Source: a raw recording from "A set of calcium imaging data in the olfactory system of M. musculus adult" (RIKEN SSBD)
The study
In vivo two-photon GCaMP imaging of the adult mouse olfactory system (sensory neuron cell bodies, their axon terminals in glomeruli, and mitral/tufted cells), comparing activity during nasal airflow and during odors at several dilutions.

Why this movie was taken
It is one odor trial of a series, triethylamine 1:100 (dilution inferred from the file name), in a living tracheotomized mouse with artificial sniffing (one cycle per 0.6 s, inferred). GCaMP3, brighter when calcium rises, is in mitral/tufted cells; that these are dendrites in glomeruli is inferred. Both panels show the same 509 x 509 µm field. Left: gray fluorescence. Right: dF/F against the 48-53 s mean; black no change, red to yellow to white increase, blue to cyan decrease. Frames are 0.429 s apart (3-frame running mean), 39.9 to 77.3 s of an 81 s recording. Stimulus times are not recorded; onset near 55 s is only inferred from sampled trials of the series. No motion or bleaching correction; sniffs are not resolved, and fast flicker or banding may be aliasing.

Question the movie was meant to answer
Does fluorescence in the field change around the inferred odor time, and if so where, in which direction and for how long?

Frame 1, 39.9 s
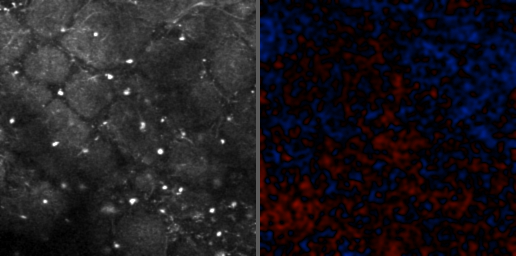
The mouse's olfactory bulb is filmed at its glomerular layer, where mitral and tufted cells probably spread the tufts of their apical dendrites: the gray panel shows rounded, faintly fluorescent domains, many roughly 80-130 µm across, separated by darker seams that probably hold juxtaglomerular cells and vessels. From other work, each glomerulus gathers axons from sensory neurons expressing one odorant receptor. Their glutamate depolarizes the tufts, and calcium enters through receptors and voltage-gated channels, brightening GCaMP3. Periglomerular and granule cells restrain this output, so an odor can excite some glomeruli and suppress others. Airflow alone can also drive sensory neurons, partly through their mechanical sensitivity (PMC8007577), so artificial sniffing supplies an ongoing background of input. Triethylamine, a volatile amine, will test which glomeruli depart from that background, and in which direction.

For now the mitral/tufted network appears to be at baseline, about 15 s before the inferred odor onset. Calcium signal differs only weakly from the reference period: slightly lower toward one side of the field, slightly higher in the opposite part, and mottled elsewhere. These broad patches do not follow single glomeruli, so shared background activity or a small focus shift explains them better than selective input; the tissue sits sideways within about 0.1 µm of its reference position. The small, intensely bright spots are perhaps cell bodies or autofluorescent deposits; they show no matching activity here.

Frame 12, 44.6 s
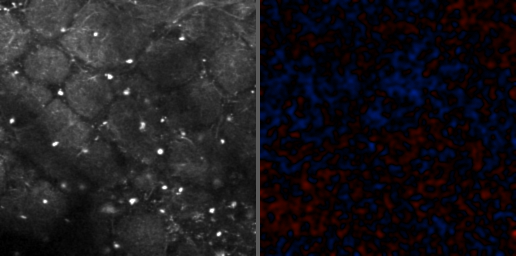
The mitral/tufted network remains at baseline: no glomerulus departs and stays away from its resting calcium level. Weak rises and falls come and go within about a second. The broad area of slightly low signal at 39.9 s has largely dissolved by 40.8 s, where part of it is instead slightly raised, and a raised patch at 42.5 s gives way to a lowered one nearby by 44.6 s. This speed favors passing activity over a slow focus shift.

Several of these patches form loose bands that run across glomeruli and the seams between them. Because a laser scan reads different rows at different moments, a rhythm shared by the whole tissue could produce such bands. That rhythm may be airflow-driven input at each artificial sniff, or movement from the pulse. Any triethylamine response must therefore be stronger, outlast this flicker and respect glomerular borders.

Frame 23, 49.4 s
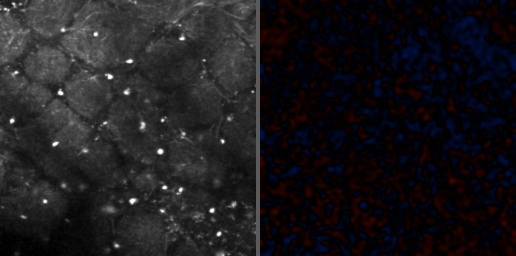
The mitral/tufted network is still at baseline, but its background fluctuation now shows some glomerular structure. The dim glomerulus just below the large vessel, in the upper part of the field, rises at 45.5 s, is near rest by 46.3 s, falls across much of its outline at 47.6 s and is slightly raised again at 48.5 s. Its brighter neighbour toward the field's edge is low at 45.5 and 46.3 s.

Because the two lie on roughly the same scan rows, row timing alone cannot give them opposite signs. Glomeruli probably receive airflow input, or local inhibition, of differing strength or phase, which slow sampling turns into irregular flicker. Local movement remains possible, and a dim baseline exaggerates fractional changes.

This corrects my earlier view: respecting a glomerular border is not enough to identify an odor response, which must also be sustained. The quieter map at 49.4 s shows no real settling by itself, since that moment belongs to the reference period.

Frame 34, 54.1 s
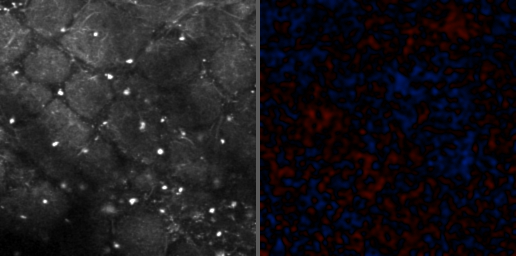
The mitral/tufted network still shows no odor response; its weak calcium fluctuations continue up to the inferred onset. The tissue near the field's top edge, above the large vessel, is low at 49.4 and 50.2 s, raised at 51.1 s, lowered again by 52.4 s and raised at 54.1 s. Such reversals fit irregularly sampled airflow input, passing inhibition or slight movement better than a steady drive. Across the baseline, part of the flicker recurs about every 1.5 s, the period at which 0.6 s sniffs would appear when sampled this slowly. This supports a sniff-linked source, although it could be neural input or movement at each sniff.

One glomerulus, below and to the side of the dim one I followed earlier, is slower: its signal is slightly low from 51.9 to 52.4 s and patchily low at 53.2 s. Local inhibition or weaker airflow drive might lower it for a second or two, as might a small focus shift. By 54.1 s the lowered area extends past its border into neighbouring tissue, which argues against selective suppression. A convincing odor response must therefore outlast a couple of seconds.

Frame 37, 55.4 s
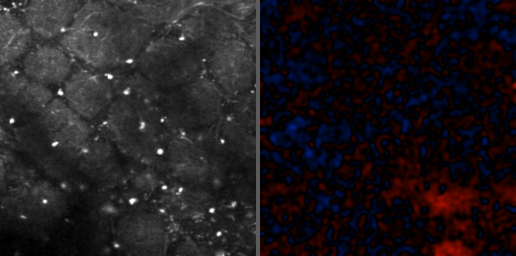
Mitral/tufted dendrites in the lower corner of the field begin a calcium rise that stands out from the background, probably the start of the triethylamine response. At 54.9 s this tissue shows only weak mottling; by 55.4 s two separate patches are up by about 12-14%, one in the diffuse neuropil among the bright spots and one at the lower edge of the field, while the named glomeruli elsewhere stay within about 2% of rest. Odor-driven sensory axons probably release glutamate there, depolarizing the tufts. The running mean blurs the onset by about one frame and understates its size.

At least two bright spots remain as gaps within the neuropil patch, so the increase belongs to the surrounding processes; this supports their being inactive or autofluorescent. A weaker raised band reaches sideways along the same rows. Odor input that arrives partway through a scan would appear first in the rows read last, so scan timing may decide which tissue seems to lead. Persistence is still untested.

Elsewhere, the lowering seen at 54.1 s fades by 54.9 s, confirming it as transient. Glomeruli on the opposite side are faintly low, still within the flicker, so suppression cannot be claimed.

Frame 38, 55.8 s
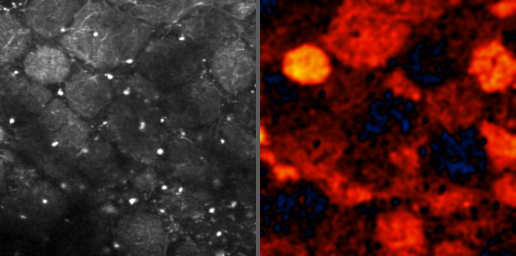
Mitral/tufted dendrites now respond glomerulus by glomerulus, as expected if triethylamine has reached the nose. Within about 0.43 s calcium jumps in a small round glomerulus on one side and in the brighter neighbour of the dim one on the other. Both also brighten in the gray panel. The large glomerulus beneath the upper vessels and one near the lower edge rise less.

The dim glomerulus stays near rest although it shares scan rows with its strongly raised neighbour, so row timing or whole-tissue movement cannot explain this pattern. Different receptor inputs probably set each tuft's glutamate drive; from other work, concentrated odors also recruit less sensitive receptors. Weak rises between glomeruli may be out-of-focus dendrites. Several glomeruli are slightly low, too faintly to claim inhibition.

The two corner patches that led the response climb further, to about 20%, but are overtaken. The lower-edge glomerulus lies on some of the same scan rows and was still at rest when they first rose, so scan timing alone does not explain their small lead; their receptor drive may cross threshold a little sooner. Persistence is still untested.

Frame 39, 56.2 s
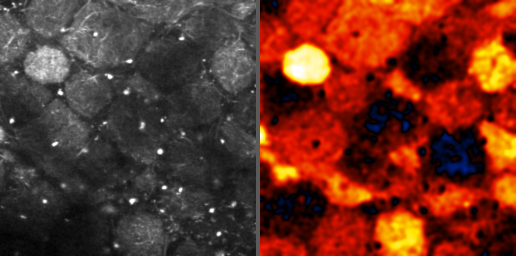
The mitral/tufted response to the probable triethylamine input looks stronger in the same glomeruli, with new weaker ones joining. Calcium in the small round glomerulus nears the top of the scale across nearly its whole outline, and it is clearly brighter in the gray panel. The dim glomerulus's bright neighbour and the one near the lower edge follow, while the large glomerulus beneath the vessels rises moderately. Glomeruli just below the round one, and farther toward the same side, now stand out weakly.

The round glomerulus remains strongest, which suggests that each tuft has its own strength of receptor input. Its signal gains about as much again as in the previous 0.43 s, just what a three-frame mean makes of one sudden jump. Its tufts therefore probably switched on within a single frame, and calcium need not be accumulating over successive sniffs.

The dim glomerulus still stays near rest. A domain below it remains slightly low as its neighbours rise, so lateral inhibition through local interneurons becomes more plausible, though the dip is still small. The bright spots remain gaps, again arguing that they are inactive.

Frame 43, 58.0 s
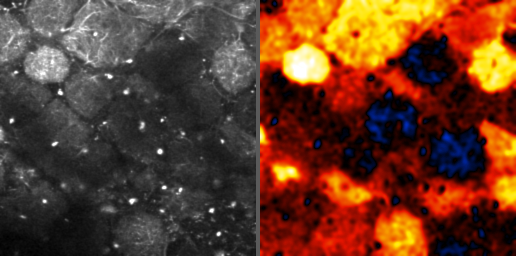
The mitral/tufted response now meets the persistence test and separates into sustained excitation, brief excitation and probable suppression. Calcium in the round glomerulus peaks at 56.7-57.1 s and by 58.0 s has lost about a third of its rise in the gray panel, a fall the map partly hides at its ceiling. The large glomerulus beneath the vessels jumps at 56.7 s and holds, while the dim one's bright neighbour eases only slightly. A glomerulus near the upper edge beside the round one joins late: barely raised at 55.8 s, it peaks at 57.1 s and then loses over a third of its rise. A broad domain below the round glomerulus loses most of its weak rise between 57.1 and 58.0 s, while the small glomerulus tucked just below the round and large ones keeps most of its own. Weak receptor drive may fail to outlast adaptation or growing interneuron inhibition.

The low domain below the dim glomerulus has stayed low since 56.2 s and deepened, a central domain follows, and the dim glomerulus itself dips from 57.5 s, first around its rim. Lateral inhibition cutting airflow-driven activity probably explains this, though slow tissue movement could contribute.

The two corner patches that led the response now part ways. The neuropil among the bright spots stays raised by more than a third, so its early rise was sustained odor drive; the patch at the lower edge is back slightly below rest.

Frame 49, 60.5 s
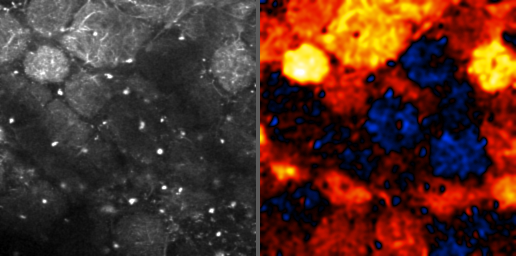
The mitral/tufted network is passing from its peak into a decline whose rate differs between glomeruli, while suppression becomes clearer. Calcium in the round glomerulus eases slowly; the large glomerulus beneath the vessels and the dim one's bright neighbour stay strongly raised. The lower-edge glomerulus instead falls steadily, dimming in the gray panel too, as does tissue at the edge beside the low domain. Receptor adaptation or interneuron inhibition may end weaker drive sooner; odor offset is unknown, so stimulus removal cannot be excluded.

The three low glomeruli stay low throughout, now by about 6-9%, and the central one and the dim one fill out toward complete discs. This persistence within glomerular outlines strengthens suppression over tissue movement, which has reached only about 1 µm sideways. Lateral inhibition probably persists, while fading out-of-focus excitation may also unmask it. Lowering between the dim glomerulus and the domain below, and patches on the opposite side, is weaker and follows borders less well, so a focus shift may contribute. Bleaching is unlikely, because steady illumination caused no decline over the 15 s before onset. A low patch appearing only at 60.5 s remains untested.

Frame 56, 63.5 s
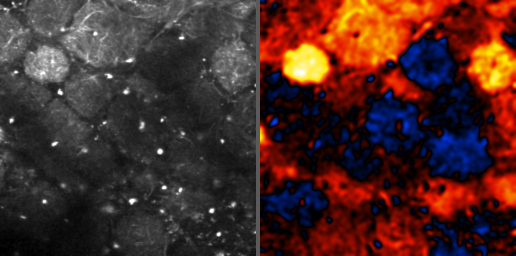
The mitral/tufted network keeps its strongest excitation while weaker responses fade, and suppression holds. Calcium in the round glomerulus stays strongly raised, while the large glomerulus beneath the vessels and, less clearly, the dim one's bright neighbour ease. The small glomerulus tucked below the round and large ones loses nearly half its rise, and two raised patches lower in the field shrink or dim, although the neuropil among the bright spots holds. Since GCaMP3 usually decays within a second or so, the round glomerulus is probably still driven, by continuing odor, triethylamine retained in the mucosa or local recurrent excitation. Adaptation or inhibition could end the weaker drive; in other work, adaptation of the sensory neurons themselves accounts for most glomerular habituation to prolonged odor (PMC4585128).

The three suppressed glomeruli persist, and the dim one becomes a fuller disc by 62.3 s. They do not all deepen together, which argues against bleaching as the main cause. A dim domain near the lower side edge, patchily low at first, fills in by 63.5 s: perhaps late inhibition, or suppression unmasked as nearby excitation fades, though slow drift remains possible.

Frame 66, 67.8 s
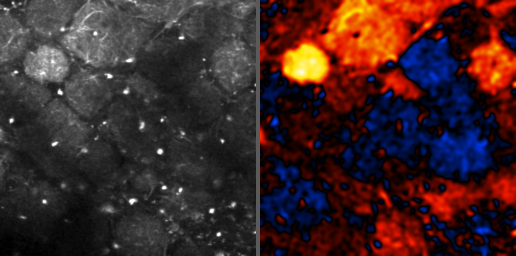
The mitral/tufted network remains divided, with one glomerulus still strongly excited while its partners drift toward rest. Calcium in the round glomerulus barely eases, whereas the large one beneath the vessels declines slowly and the dim one's bright neighbour falls further, mostly losing its strongest signal by 67.8 s. More than ten seconds after onset, this difference suggests that glomerulus-specific receptor drive or adaptation sets duration, since a shared GCaMP3 decay would not.

The lower-edge glomerulus, which I described as falling steadily, is modestly higher from 64.4 to 67.4 s, and the neuropil among the bright spots strengthens too: perhaps renewed drive or relief from inhibition, though slight focus change could do this. In the last frame that neuropil and the tissue beside it at the field's edge lose about 40% of their rise in one step, the sharpest drop since the peak. One weak sniff or a real loss of drive could cause it.

The dim glomerulus's near-rest centre fills in, so its suppression is now more uniform. The central one instead becomes patchier by 67.8 s, when tissue between the low glomeruli also drops and blurs their borders. Lateral inhibition still best explains the discs, but this late spread may be movement, focus change or absorption by increased blood volume. It appears mainly in the last frame, so it may be flicker.

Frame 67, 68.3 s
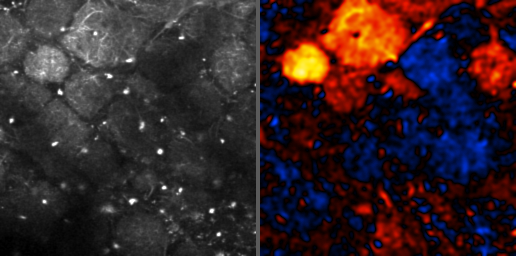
Excitation in the mitral/tufted network weakens in several places at once over this 0.43 s, more than the usual flicker. The dim glomerulus's bright neighbour loses about a third of its remaining rise, the round glomerulus nearly a fifth, though it is still the most strongly raised, and the lower-edge glomerulus almost half. The large glomerulus beneath the vessels holds, so its tufts probably still receive drive or recurrent excitation, and the small one tucked below it rises slightly.

The largest shift is again in the neuropil among the bright spots beneath the low domain, which falls nearly to rest along with the tissue beside it, continuing the drop of the previous frame. Such a fall is too quick and crosses too many borders to be separate glomerular inhibition. A shared loss of sensory drive, visible first in the part of the field scanned last, is likelier, but a weak sniff could look the same; the running mean makes consecutive frames share data.

Tissue between the suppressed glomeruli stays low and their outlines stay blurred. This slightly weakens my suggestion of flicker, although persistence is not yet shown.

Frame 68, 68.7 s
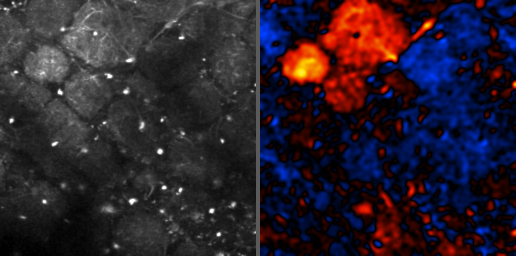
Excitation in the mitral/tufted network keeps falling in several strongly driven glomeruli together, now the sharpest step for the glomeruli on the upper rows. Within 0.43 s the dim glomerulus's bright neighbour drops from clearly raised to scattered patches near rest and dims in the gray panel. The large glomerulus beneath the vessels, which held a frame ago, and the round one each lose about a third of their rise, though both remain well above baseline. Such a shared fall suggests that sensory axons are losing drive, perhaps because the odor has ended, leaving GCaMP3 to decay. It follows the drop that began in the lower tissue about a second earlier, which makes one weak sniff less likely; the next seconds should settle this.

The weakly raised glomerulus nestled below those two holds, so whole-field dimming is unlikely. However, tissue near the upper edge falls as well, so scan timing or a focus shift may contribute.

The dim glomerulus deepens a little, to about 15% below rest, while lowering spreads around it. Its glomerular suppression may therefore be joined by a shared loss of signal, and the new surrounding low area is too diffuse and brief to call lateral inhibition.

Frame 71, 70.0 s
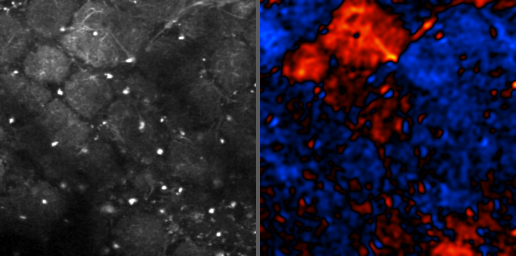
Mitral/tufted excitation keeps falling for more than two further sniff cycles, so the drop that began around 68 s was probably the start of response decline rather than one weak sniff. The round glomerulus, sustained since onset, drops in each frame until its strongest signal is gone and it no longer outranks the large one beneath the vessels, which eases only a little. This pace could fit GCaMP3 decay after its sensory axons lose drive; odor offset remains a guess. The large one's tufts may still receive input or recurrent excitation. The nestled glomerulus, which I said was holding, also falls to patches near rest, just later.

The dim one's bright neighbour passes slightly below rest, while the dim one stays low: perhaps outlasting inhibition. The central glomerulus, suppressed during the response, instead passes slightly above rest from 69.1 to 70.0 s. The corner patches now change places: the neuropil among the bright spots, excited throughout, sinks about 10% below rest, while the patch at the lower edge, which rose only briefly at onset and then went low, climbs to nearly 30%. Rebound from inhibition or an off-response is possible, but unproven. Paired rises and falls around bright spots show a sideways offset of about 1 µm from baseline; it hardly changes here, so such movement does not explain the decline, though focus shift might contribute.

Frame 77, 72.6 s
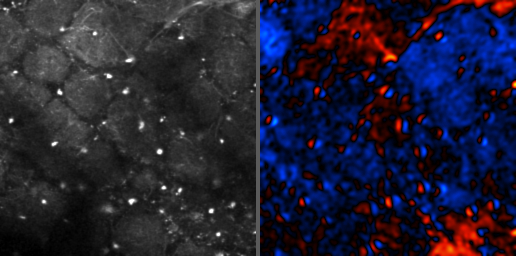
The last strong mitral/tufted excitation now collapses toward baseline. The large glomerulus beneath the vessels, which I suggested might still receive input, loses about half its signal between 70.0 and 70.9 s, then fades slowly and patchily. The round glomerulus falls alongside it and is only scattered weak patches by 72.6 s. A fast drop with a slow tail fits sensory axons losing drive, GCaMP3 clearing calcium, and perhaps some triethylamine lingering in the mucosa. The nestled glomerulus slips slightly below rest by 71.3 s.

The dim glomerulus stays low as excitation ends, and its outline stands out clearly. Inhibition may outlast the drive that recruited it, but a lasting focus change or more blood in the tissue now competes more seriously, because weak lowering is widespread. Bleaching fits poorly, since the same illumination caused no decline before onset.

The rise of the patch at the lower edge persists at about 30%, so it is more than flicker. The sideways offset of the bright spots grows from about 1.0 to 1.7 µm here, which probably explains part of the brightening of fibres along the upper vessel. It does not explain the lower-edge patch, whose rise is unchanged when the tissue is realigned. Rebound or an off-response becomes more plausible there, though focus change remains possible; in other work about 2% of responding glomeruli show off-responses (PMC3578271).

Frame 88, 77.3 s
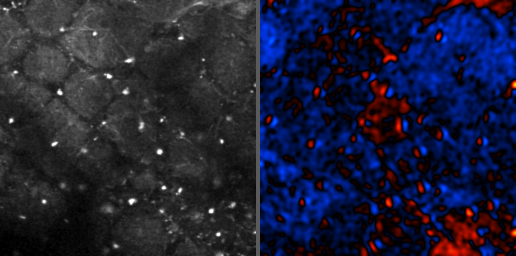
The mitral/tufted network finishes returning toward baseline. The large glomerulus beneath the vessels holds its weak residual signal to 73.4 s, then thins to scattered patches by 75.2 s, and the round one loses its last traces. This tail is slower than GCaMP3 decay alone would predict, so a little triethylamine or recurrent activity may have lingered. Strong excitation thus lasted about 12.5-14 s, with a weak remnant for several more.

The dim glomerulus stays low to 76.4 s but blends into its surroundings at 77.3 s, too late to establish recovery. Its formerly excited neighbour is now similarly low, so post-response inhibition, focus drift or altered blood volume could contribute; the earlier glomerulus-specific dips remain the better evidence for lateral inhibition.

The central glomerulus stays within a few percent of rest, ending weakly raised, while the lower-edge patch remains raised but eases to about 20%. The sideways offset peaks near 2 µm around 75 s and then partly recovers as the fibres along the upper vessel fade, so displacement accounts for some of the fibre signal. Neither the central glomerulus nor the lower-edge patch depends on it; rebound, off-response and focus change remain possible.

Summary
In the olfactory bulb, mitral and tufted cells probably receive receptor-specific sensory input through dendritic tufts in glomeruli, while interneurons restrain their output. GCaMP3 reports the resulting calcium. From 39.9 to about 55 s these cells showed only weak, rapidly reversing fluctuations, partly with the 1.5 s rhythm that 0.6 s sniffs would show at this sampling. Signal rose in two patches of the lower corner at 55.4 s, then jumped in several glomeruli from 55.8 s. The small round glomerulus peaked at 56.7-57.1 s; the large glomerulus beneath the upper vessels and the dim glomerulus's bright neighbour also stayed strongly raised, while weaker responses faded sooner. Three glomeruli (the dim one, a central one and a domain below the dim one) fell below rest from about 56-58 s, probably through lateral inhibition. Excitation began falling at 67.8 s in the lower tissue and at 68.3-68.7 s higher up, and had largely collapsed by 72.6 s, perhaps because odor drive ended, leaving a weak remnant until about 75 s. The central glomerulus then passed slightly above rest and a patch at the lower edge clearly so, while most tissue ended slightly below baseline.

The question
Yes, within limits. Fluorescence changes just after the inferred onset: frames from 55.8 s, and especially 60.5 s, show strong increases confined to glomeruli, against the weak mottling before 55 s. The strongest last about 12.5-14 s; weaker ones last from a second or so to several seconds. Two repeat trials of the same odor begin at 55.4-55.8 s and decline from about 67.4-68.3 s in mostly the same glomeruli, so the response is locked to the trial schedule. Decreases of about 6-10% within glomerular outlines are convincing at 60.5 s. The domain below the dim glomerulus and the central one are also suppressed in both repeats; the dim one first rises there and becomes only slightly low, so its suppression is less reproducible. How long decreases last is unclear, because lowering becomes widespread after about 68 s. Bleaching is unlikely, since the 15 s before onset are flat; focus or blood-volume change could contribute. The movies cannot prove that triethylamine, rather than the change in airflow, caused the responses, or give latency after delivery, because stimulus times and a blank trial are missing.

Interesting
1. Tissue suppressed during the response is raised afterwards. The central glomerulus goes from about -7% to +4%, and a patch at the lower edge rises briefly at onset, falls to about -9%, then climbs to about +30%. Both repeats show the same sequence, and realigning the tissue does not remove it. This could be rebound after inhibition or an off-response, known in about 2% of responding glomeruli in other work (PMC3578271). Confidence is moderate for the lower-edge patch and low to moderate for the weak central rise. Test with blanks, varied odor duration and GABA-receptor block.

2. Excited glomeruli keep different time courses here: the bright neighbour fades early, the round one stays high until it falls within about 2 s, and the large one falls slightly later. In the repeats the round one sags much sooner, so its long plateau is not a fixed property. Receptor adaptation, drive or local inhibition could set duration; adaptation of sensory neurons dominates habituation in other work (PMC4585128). Test by imaging sensory terminals and mitral/tufted dendrites together while varying odor duration.

3. Suppression is selective: three glomeruli dip while neighbours rise, so inhibition may follow specific connections rather than distance alone, as when single mitral/tufted cells are inhibited by only a few scattered glomeruli (PMC6367436). Confidence is moderate. Test with a dilution series and single-glomerulus optogenetic activation, using a calcium-independent reference fluorophore to exclude focus and blood-volume effects.

